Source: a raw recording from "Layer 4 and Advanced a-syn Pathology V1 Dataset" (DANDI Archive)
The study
Alpha-synuclein preformed fibrils, which seed Lewy-like aggregates, were injected into mouse primary visual cortex (V1). Neuronal calcium was imaged there in vivo to follow layer 4 activity 3-6 months after injection and, in another mouse line, activity at an advanced stage of pathology.

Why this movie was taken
It is one of many runs in that collection, not chosen for what it shows. It is a visual stimulation run (labelled DG, read as drifting gratings; stimulus times not stored) in live Scnn1a-Cre:GCaMP8s mouse 1001, 3 months after injection. The file does not say whether this mouse got fibrils or was a control. Two-photon imaging shows GCaMP8s, mainly in layer 4 excitatory neurons; it brightens when they fire and does not label aggregates. Left: fluorescence at fixed contrast. Right: same field, dF/F against each pixel's 30th percentile in this clip, 0% (black) to +109% (white); speckle is noise and embossed edges are tissue motion. The clip is raw frames 654-1253 of 1500 (10 Hz), 4 averaged per frame: 150 frames, 0.4 s apart, 0-59.6 s. Frames were rigidly aligned and smoothed; bleaching was not corrected. Scale not recorded; the view may be rotated or mirrored.

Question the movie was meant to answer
Which cells change in calcium signal during the run, when, and are the changes shared across the field or separate?

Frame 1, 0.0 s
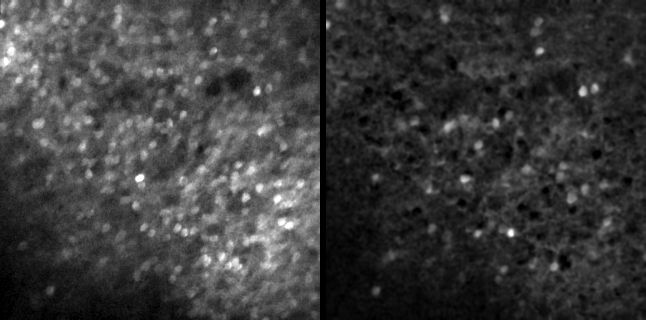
Layer 4 excitatory neurons are V1's main recipients of visual input from the thalamus, passing it on chiefly to layer 2/3. Here they carry GCaMP8s: spikes open voltage-gated calcium channels, calcium binds the sensor, and the soma brightens within tens of milliseconds and fades over a few hundred, so each 0.4 s frame sums recent firing. Packed small somata sit in a hazy neuropil of dendrites and axons, and the unlabelled dark gaps among them are probably blood vessels. In mouse V1, neurons preferring different orientations are intermixed, so a grating should recruit a scattered subset, whereas arousal or locomotion tends to shift many cells together. The run can test which pattern dominates; whether fibrils have altered it cannot be judged from this mouse alone.

At this moment activity is sparse and distributed. A few dozen somata stand above their own baselines, including an adjacent pair beside the vessel-like gap and a strongly active cell lower in the field, while most neighbours stay quiet. The neuropil is only mildly raised, and many somata appear as dark holes in it, at or below baseline. Brightness in the raw image mostly reflects expression, depth and resting calcium, so it is a poor guide to firing. Whether a grating is on is unknown.

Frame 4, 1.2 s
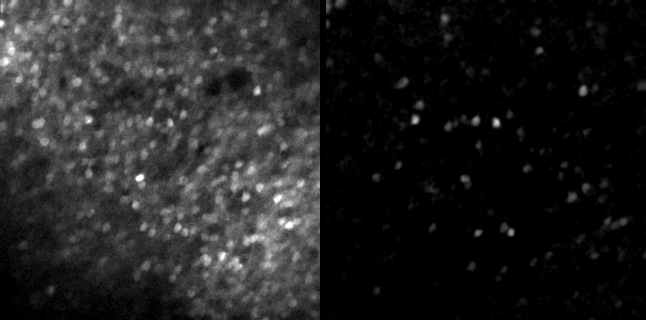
The layer 4 population splits into a shared and a private component: the neuropil loses its calcium signal across the whole field, while individual somata follow their own time courses. The neuropil stays modestly raised through 0.4 s, drops by 0.8 s and is at or below baseline at 1.2 s, so the somata that had been dark holes in it no longer stand out. Synchronous input to many dendrites and axons probably waned, as at the end of a grating or a dip in arousal; a small shift in depth could contribute.

Against that decline, a few cells in the band below and beside the vessel-like gaps brighten, peaking near 0.8 s, and a small group farther to one side switches on between 0.4 and 0.8 s. The strongly active lower cell fades steadily, and one of the adjacent pair drops out while its partner persists. Neighbours thus diverge, which suggests differing stimulus preferences or offset responses, and the drop cannot be a purely uniform loss of signal.

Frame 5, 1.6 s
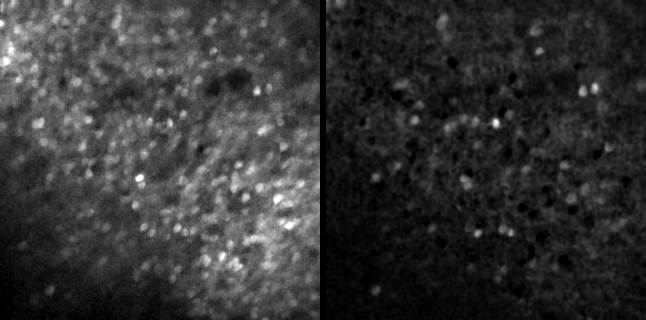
The shared input returns: neuropil calcium rises across the field within one 0.4 s step, while many layer 4 somata stay at or below baseline and reappear as dark holes. A uniform gain in brightness would have lifted those somata too, so this is probably synchronous activity in axons and dendrites that leaves many cell bodies silent, though a depth shift is not excluded. The fall and return within about a second weaken my suggestion that a grating had ended; a fluctuation in cortical state, or drive following the grating's drift, now fits at least as well.

The somata do not simply follow this rise. Beside the vessel-like gap, the neuron that had dropped out fires again and outshines its persisting partner. The brightest cell of the central band stays active while several neighbours in that band fade, so that group is not acting as one ensemble.

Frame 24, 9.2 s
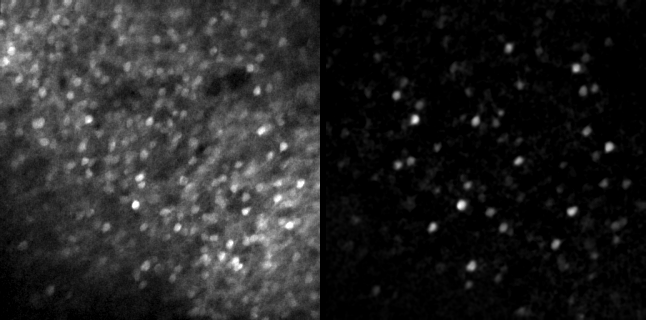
The active layer 4 set turns over: a new subset of cells is recruited while many earlier ones fall quiet. Two somata in the middle of the field brighten strongly by 2.0 s, and several neighbours join at 4.0 s, with nearby neuropil rising more than neuropil on the vessel side, so this drive is partly local. Recruitment is broadest at 4.8-5.2 s, when nearly forty somata stand out and neuropil is raised across the field. Most of the central cluster then fades, but one cell below it is strong from 5.6 to 9.2 s. GCaMP8s decays in a fraction of a second, so this cell is probably still firing repeatedly. Two more cells farther toward the bright-neuropil side switch on by 8.0 s, while the pair beside the vessel-like gap dims after 5.6 s and a neighbour there stays active.

Staggered onsets suggest changing stimulus preferences or independent drive rather than one shared wave. Neuropil keeps swinging, and by 9.2 s is at baseline while somata remain active, so the two are separable. The streaked texture at 8.0 s points to slight tissue motion, making a purely synaptic reading of such swings less secure.

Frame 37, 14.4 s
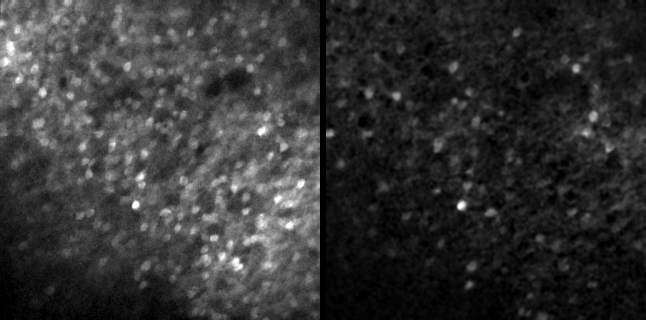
The layer 4 set active at 9.2 s holds together, then falls quiet as a group: more than twenty scattered somata stay raised through 10.8 s, weaken by 12.0 s and are mostly faint at 12.8 s. This shared decline after staggered onsets could mark the end of a grating that suited these cells, though the neuropil also sinks to or below baseline, so lower arousal or a depth shift could contribute.

Recovery is selective. The persistent cell in the lower middle dips at 12.8 s but is strong again by 13.6 s, while most former partners remain weak, so it probably has its own drive. By 14.4 s neuropil rises widely around silent somata, and a small cluster with a bright local halo appears below the vessel-like gap, toward the bright-neuropil side.

The tissue holds its lateral position to a fraction of a cell's width during the neuropil rises at 10.8 and 14.4 s, so sideways motion does not explain them; renewed network input is plausible. A change of focal plane is still possible, and a crescent-shaped soma in the new cluster makes its recruitment less certain.

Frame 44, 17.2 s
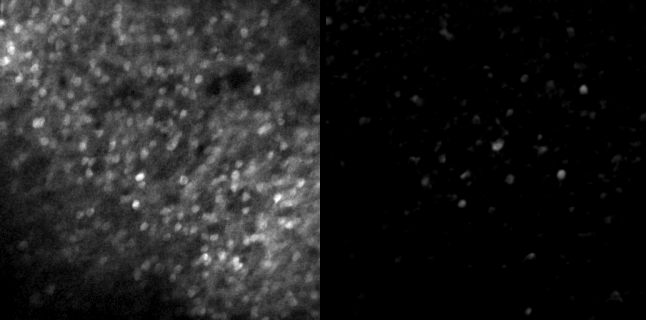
The active layer 4 set turns over again, one cell at a time. The cluster below the vessel-like gap, crescent-shaped soma included, stays raised through 15.2 s while the neuropil falls and rises around it, so its recruitment now looks more credible; it then fades. As it does, a soma toward the middle of the field rises at 14.8 s and peaks at 15.2 s, a neighbour on the bright-neuropil side is strong by 16.0 s, and cells beside the gap and in the centre strengthen from 16.4 s. These staggered handovers fit separate tuning or phase preferences better than one shared trigger. The persistent lower-middle neuron weakens after 15.2 s without going silent.

Neuropil fluctuates regionally: from 16.0 to 16.8 s the bright-neuropil side is near baseline while the opposite side stays slightly raised, suggesting either uneven input or a tilting focal plane. By 17.2 s it collapses everywhere, yet several somata persist, so shared input or arousal probably fell, though axial motion could add to this.

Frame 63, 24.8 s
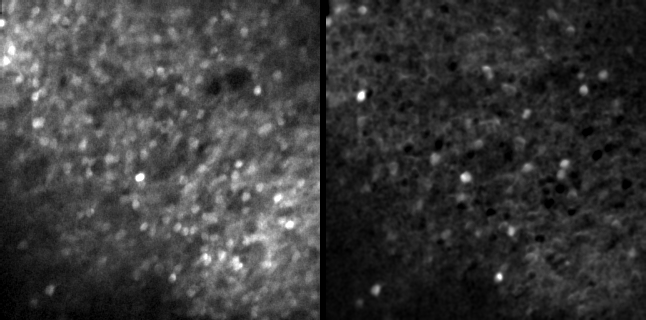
The layer 4 population moves from one active band to a more dispersed set. Between 19.6 and 20.8 s, several somata in a band across the middle of the field brighten together, including an adjacent pair. They dim but stay above baseline at 22.4 s, even as neuropil calcium collapses again, so local firing outlasts the shared signal. Near-simultaneous recruitment suggests common drive to this subset, perhaps a new grating, and is less staggered than the earlier handovers.

The band then breaks up. The adjacent pair fades, while the brightest central neuron dips and is strong again at 23.6 s and still active at 24.8 s. Elsewhere, a cell joins its active neighbour by 23.6 s, and by 24.8 s isolated neurons near the field's edges fire strongly.

Neuropil now rises broadly around many silent somata. The field's fine structure also changes somewhat between about 23 and 25 s, though it shifts by less than a pixel, so a change of focal plane may add to renewed network input or arousal.

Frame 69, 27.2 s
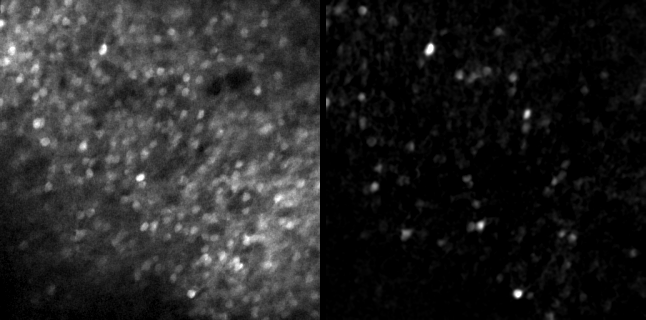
Individual layer 4 neurons take over from one another while shared input fades. As the edge neuron active at 24.8 s dims, its neighbour switches on by 25.6 s and stays strong through 27.2 s. A thin process extending from this cell brightens with it, probably a dendrite in which spikes and synaptic input open calcium channels. A neuron on the far side of the field starts at 25.6 s, peaks at 26.0 s and weakens; another begins at 26.4 s and is intense by 26.8 s. One below the vessel-like gap strengthens to about 26.0 s and persists, joined by its neighbour. These offsets again favour separate drives over one trigger.

The brightest central neuron in the raw image falls close to its own baseline, so standing brightness is not activity.

Neuropil, raised through 26.0 s, weakens and then drops everywhere at 27.2 s, erasing the dark holes. Strong somata survive, so falling network input or arousal is plausible, with a focal shift still possible.

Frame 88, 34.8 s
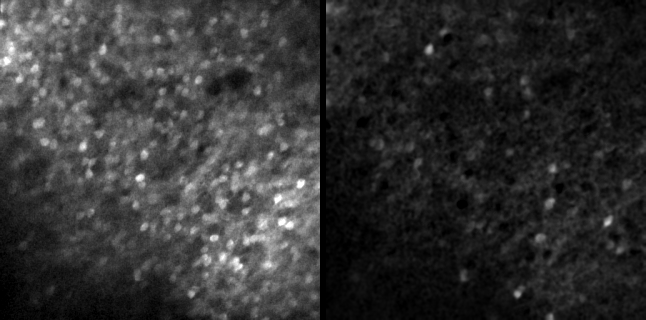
Two layer 4 neurons at opposite edges of the field hold a sustained response while others join and leave around them. Both are strong in every sampled frame from 27.2 to 32.4 s and weaken by 34.8 s; given GCaMP8s kinetics, they are probably firing repeatedly. A scattered group, including the lower-middle neuron and an adjacent pair on the bright-neuropil side, is dim at 28.4 s, switches on together at 29.2 s and stays strong at 29.6 s, then fades unevenly by 32.4 s. The active set roughly doubles in that one step, alongside a brief neuropil rise of about 6% that is gone by 29.6 s. A common input probably recruited this ensemble, perhaps a grating suiting it, and the cells' calcium outlasted the shared signal.

By 34.8 s the lower-middle neuron is lost in the background, and a few somata on the bright-neuropil side take over, one already raised at 33.6 s. Neuropil now rises everywhere around silent cell bodies, suggesting renewed shared input or arousal. Streaking at 33.6 s signals tissue motion, so a focal shift could explain part of this changeover.

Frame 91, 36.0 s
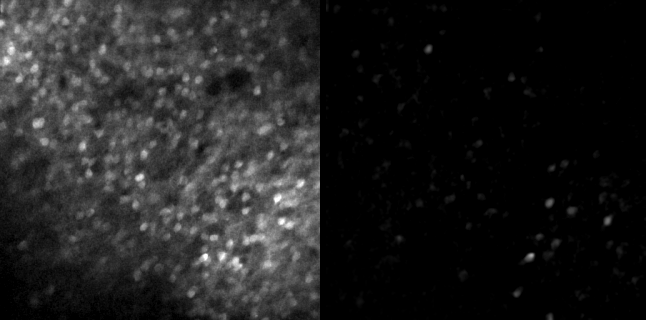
The layer 4 network loses its shared signal while a few neurons on the bright-neuropil side gain activity. Neuropil calcium wanes stepwise from 34.8 s to below baseline at 36.0 s, and the silent somata seen as dark holes disappear with it. The active cell bodies keep their positions during this fall, so sideways motion is an unlikely cause; waning network input or arousal fits better, though an axial shift remains possible.

Against that decline, one soma starts faintly at 35.2 s, is strong by 35.6 s and is the brightest at 36.0 s, with a short tail that is probably a proximal dendrite. A second switches on by 35.6 s between two neurons that stay active throughout. Meanwhile a rounded neighbour and a nearby pair dim, as does the cell at the lower edge. Such opposite changes within one small area favour distinct drives, perhaps different grating preferences or phases, over a common gain change.

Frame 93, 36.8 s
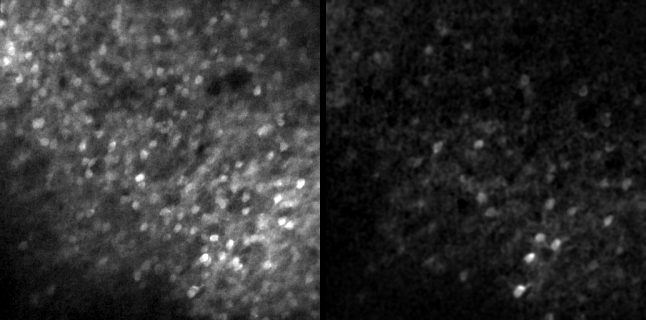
The layer 4 network regains shared input, and a local group then fires more strongly. Neuropil calcium rises modestly by 36.4 s, most clearly on the bright-neuropil side, while the active somata there barely change. By 36.8 s four of them brighten together: the neuron that was brightest at 36.0 s, its two weak neighbours, and a cell near the lower edge. Fine processes light up beside this edge cell and one of the neighbours, probably proximal dendrites invaded by spikes. Several somata toward the middle of the field also switch on.

Recruitment following the neuropil rise fits incoming drive that brings selected cells to threshold, perhaps through a shared grating preference or phase. It is not a common gain change, because two nearby active neurons on the same side hardly change and the cell on the vessel side fades. The tissue keeps its lateral position as neuropil rises, so sideways motion is not the cause, though a small focal shift could still contribute.

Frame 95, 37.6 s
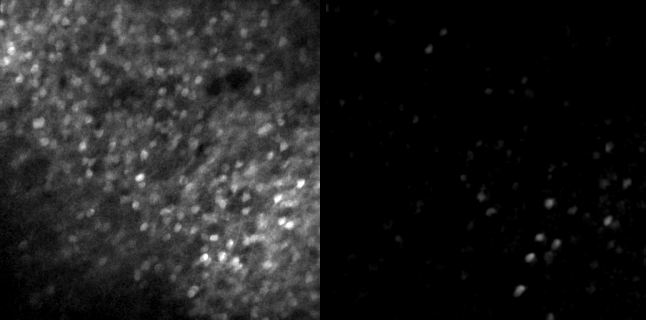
The layer 4 network loses its shared signal again, but the neurons recruited with it stay active. Neuropil calcium falls unevenly: the vessel side is mostly near baseline by 37.2 s, while the lower middle and bright-neuropil side remain slightly raised until a field-wide drop at 37.6 s. The edge cell and its three partners dim but clearly persist, so their drive outlasts the shared input that preceded it. Part of this dimming is probably lost out-of-focus neuropil light. Their fine processes fade by 37.6 s, consistent with faster calcium clearance in thin dendrites, though they could simply have left the focal plane.

A soma above the group instead strengthens at 37.2 s and remains bright, and on the far side one neuron rises from a faint signal to clear activity. Two central neurons bright at 36.8 s fade out. These opposing changes favour separate drives. Active somata hold their aligned positions, arguing against lateral motion, but lower network input and an axial shift both remain possible.

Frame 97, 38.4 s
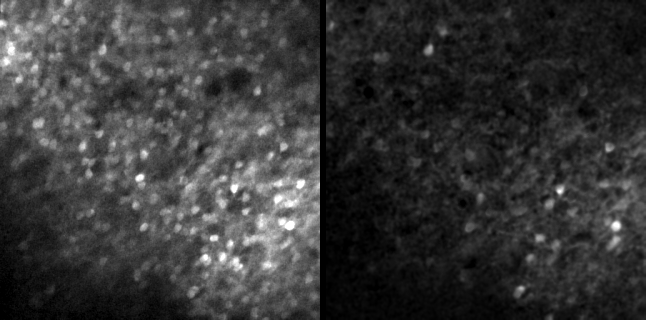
Shared input returns to the layer 4 network, and activity passes between immediate neighbours. Neuropil calcium begins to rise at 38.0 s, mainly on the bright-neuropil side, then climbs across the field by 38.4 s around silent somata. Lateral position hardly changes through this rise, so it is hard to blame on sideways motion. A local input that then spreads, or rising arousal, is possible, though an axial shift could add to it.

On the bright-neuropil side, one of two adjacent neurons fades from 37.6 s as its partner brightens at 38.0 s and becomes intense at 38.4 s. An elongated soma below them, possibly two touching cells, strengthens too. Toward the middle, the soma that strengthened at 37.2 s dims while the cell beside it switches on strongly. Two of the edge cell's partners weaken, and a far-side neuron brightens. Such exchanges suggest intermixed cells with different orientation or phase preferences, perhaps as the grating drifts or changes.

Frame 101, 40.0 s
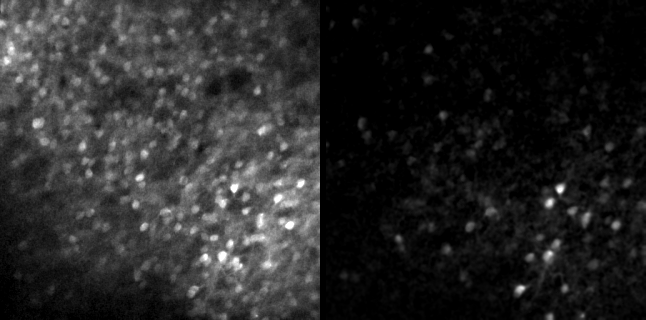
The layer 4 network again loses its shared signal, while local firing concentrates in a few neurons on the bright-neuropil side. Neuropil calcium declines stepwise from 38.4 s and is near or below baseline across most of the field by 40.0 s. Over the same interval two adjacent neurons become strongly active together: the weaker one catches up at 38.8 s, both are intense by 39.2 s, and they are still strong at 40.0 s. Neighbours can therefore share drive as well as exchange activity, perhaps through similar tuning or common thalamic input.

The intense neuron from 38.4 s fades steadily and the elongated soma below it nearly disappears, while another elongated soma switches on by 39.2 s and strengthens. Nearer the persistently active edge cell, a soma emerges from a diffuse streak at 39.2 s and is bright by 40.0 s, with a thin process below it, probably its dendrite. The active somata hold their positions, so lower network input or arousal fits the neuropil loss, though an axial shift could contribute.

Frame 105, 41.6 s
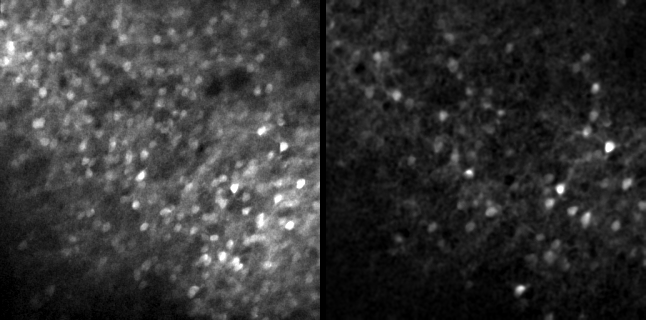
The layer 4 network moves from a few locally active neurons to wider recruitment as shared input returns. Neuropil calcium stays near or below baseline over most of the field through 40.4 s, starts to rise at 40.8 s and climbs across the field by 41.6 s, again leaving silent somata as dark holes.

Recruitment is staggered. Below the vessel-like gap, one neuron appears by 40.8 s and is intense from 41.2 s; a central neuron follows at 41.2 s, and several far-side somata by 41.6 s. Meanwhile one left-of-centre cell peaks at 40.8 s then fades, and the group near the persistent edge cell dims. This fits rising common input combined with cell-specific tuning or phase, though a grating change is unproven.

Persistent somata hold their positions throughout, and the regular fine stripes at 40.8 s are scan noise rather than movement, so lateral motion does not explain the rise. A small axial shift remains possible.

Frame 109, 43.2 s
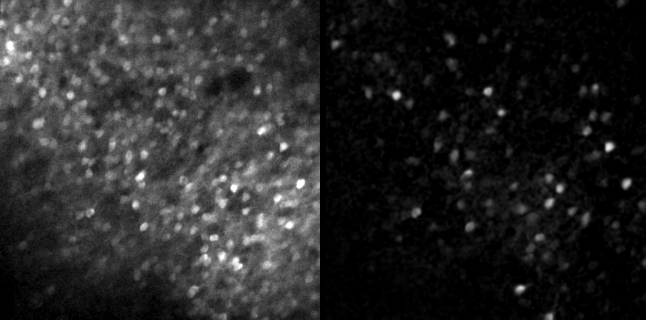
The layer 4 network loses its shared signal again while a changing set of neurons keeps firing. Neuropil calcium stays raised through 42.4 s, where it peaks, eases at 42.8 s and collapses across the field by 43.2 s. The vessel-like gap brightens along with the tissue around it, as expected if fluorescence from axons and dendrites above and below spreads into it, so the gap cannot tell neural calcium from a change in brightness. The somata can: their separate time courses rule out a pure gain change, though an axial shift remains possible.

Somata change on their own schedules. On the side away from the bright neuropil, one neuron strengthens to 42.8 s and persists, while its neighbour peaks at 42.0 s and fades. The central neuron intense at 41.6 s weakens, as an adjacent cell switches on at 42.4 s. A neuron beyond the gap builds from 42.4 s and is strongest at 43.2 s, and two more, one at the lower edge, appear as neuropil collapses. Rising cells during a shared loss again suggest separate, probably tuning- or phase-specific, drive.

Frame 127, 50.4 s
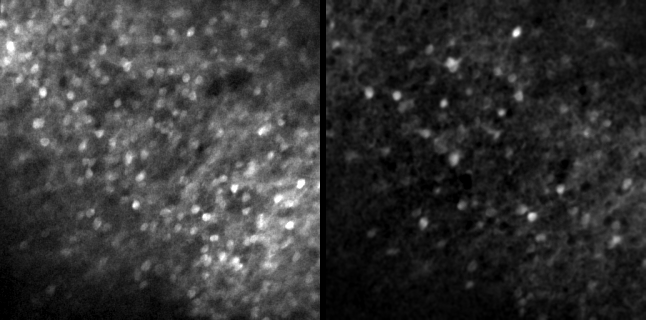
The layer 4 network goes through two more cycles of shared input, and this time part of the same ensemble returns with each. Neuropil calcium is low at 43.2 s, lower at 44.4 s, up by 46.8 s, low again at 48.0-49.2 s and raised at 50.4 s. At both peaks the same group on the side away from the bright neuropil stands out, including an adjacent pair, while some of the same silent somata stay dark. Recurrent drive to similarly tuned cells could produce this, though added out-of-focus light must lift them somewhat.

One of the pair stays active throughout. Elsewhere cells exchange: the neuron beyond the gap fades by 46.8 s and one nearby is strong at 48.0 s, with an elongated soma, both during low neuropil. By 50.4 s an upper-edge neuron has switched on strongly.

At 44.4 and 49.2 s, nearly all active cells dim in place. Lower network input is plausible, but so is an axial shift or lost background light.

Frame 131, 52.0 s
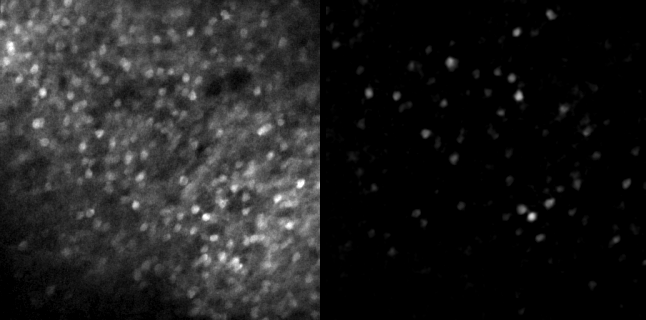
The layer 4 network loses its shared signal once more, unevenly and then abruptly, while activity changes hands between immediate neighbours. Neuropil calcium roughly halves from 50.4 to 50.8 s, holds near that level to 51.6 s, then collapses across the field by 52.0 s. Active somata stay sharp and in place, but nearly all dim with the collapse, typically by about a quarter beyond the loss of surrounding light. Waning common input to cell bodies and processes alike fits this, and a small axial shift remains possible.

On the bright-neuropil side, one neuron fades steadily from 50.4 s as a neighbour appears at 51.2 s, strengthens to 51.6 s and persists at 52.0 s, beside a pair that stays active throughout. A neuron beside the vessel-like gap is strongest at 50.8-51.2 s and then declines. The upper-edge neuron peaks near 50.8 s and weakens, and another nearer that edge is on by 51.6 s. Opposite changes in adjacent cells before the collapse again suggest separate drives, probably different orientation or phase preferences.

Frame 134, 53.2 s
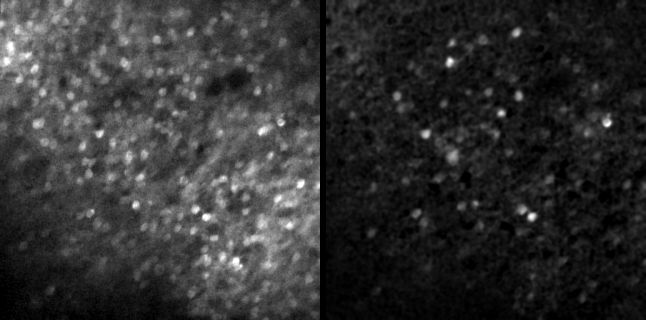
The layer 4 network passes through a brief trough, then shared input returns and the active set is partly re-sorted. At 52.4 s neuropil calcium is still below baseline and nearly all active somata dim further in place, the weak ones vanishing. Lower network drive, an axial shift or lost background light could each dim cell bodies and neuropil together. From 52.8 s neuropil climbs across the field, and silent somata reappear as dark holes by 53.2 s.

Several neurons, including the adjacent lower-middle pair, survive the trough and strengthen again, but recovery is not uniform. On the bright-neuropil side, a neuron switches on at 52.8 s and is intense by 53.2 s; its dark centre probably marks a nucleus that excludes GCaMP8s. A central soma brightens with a diffuse halo, suggesting local dendritic or axonal activity. Meanwhile, a neuron on the opposite side and one near the upper edge fade into background, so returning input again recruits selectively, as differing tuning or phase preferences could explain.

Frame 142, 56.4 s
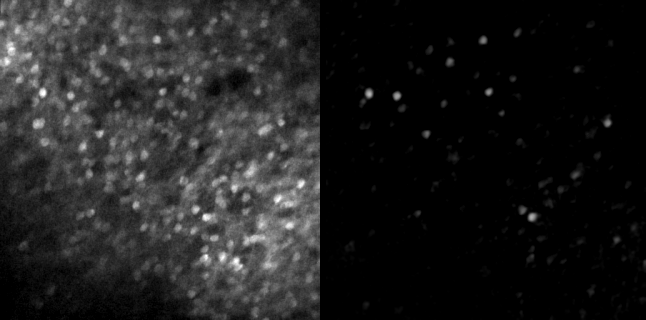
The layer 4 network recruits a small ensemble on the side away from the bright neuropil, and its firing outlasts the shared input. While neuropil is still raised at 53.6 s, one neuron there strengthens; its neighbour, then weaker, is intense by 54.0 s, as is an upper cell. Fine processes light up beside both late cells at 54.0-54.4 s, probably dendrites carrying spikes or synaptic calcium. By 54.8 s they look faint, largely because the surrounding neuropil has dropped. The upper cell's process has lost about half its own contrast while its soma keeps most of its signal, as expected if thin dendrites clear calcium faster, but the other process fades much less, so the evidence is weak.

Neuropil falls by 54.8 s, partly recovers at 55.2 s, then drops to or below baseline by 56.4 s. The rebound adds no strong new cells, so shared input alone does not set who fires. A neuron beyond the vessel-like gap flares at 53.6 s and decays over about a second, and the haloed central soma fades. By 56.4 s most survivors have dimmed in place, so waning drive, lost background light or axial motion may contribute; one of the lower-middle pair stays strong.

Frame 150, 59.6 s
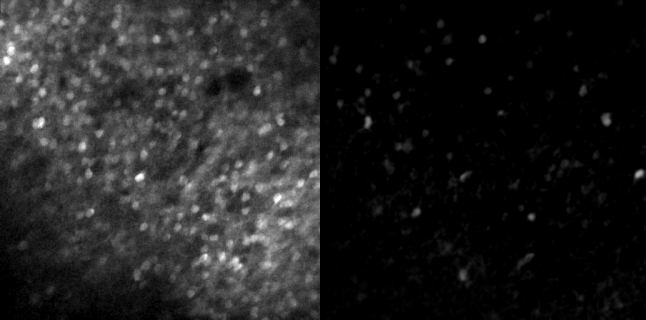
The layer 4 network completes one more cycle of shared input, and a partly different set of neurons is active when it ends. Neuropil calcium returns at 56.8 s, is raised around silent somata through 58.4 s, and is near or below baseline by 59.2 s. During the rise, two touching somata on the bright-neuropil side intensify to 57.6-58.0 s, while the stronger lower-middle neuron stays bright, then fades.

Others keep separate timing. A neuron at the field's edge appears at 58.0 s, is clear by 58.4 s and strongest at 59.2-59.6 s, despite the neuropil loss. On the opposite side, the ensemble recruited near 54 s fades as a neighbour switches on, with thin processes that are probably dendrites. Crescent-shaped signals at 59.6 s make some weaker changes suspect.

Across the run, neuropil fluctuations are shared and somatic firing is mostly cell-specific. The neuropil tends to rise and fall about every 4 s. Four other grating runs of this dataset, in three mice including this one, share that period, and one spontaneous run in another mouse does not, so a repeating stimulus probably paces part of it, on top of network state and perhaps axial motion. Which grating drives which cell remains untested without stimulus times.

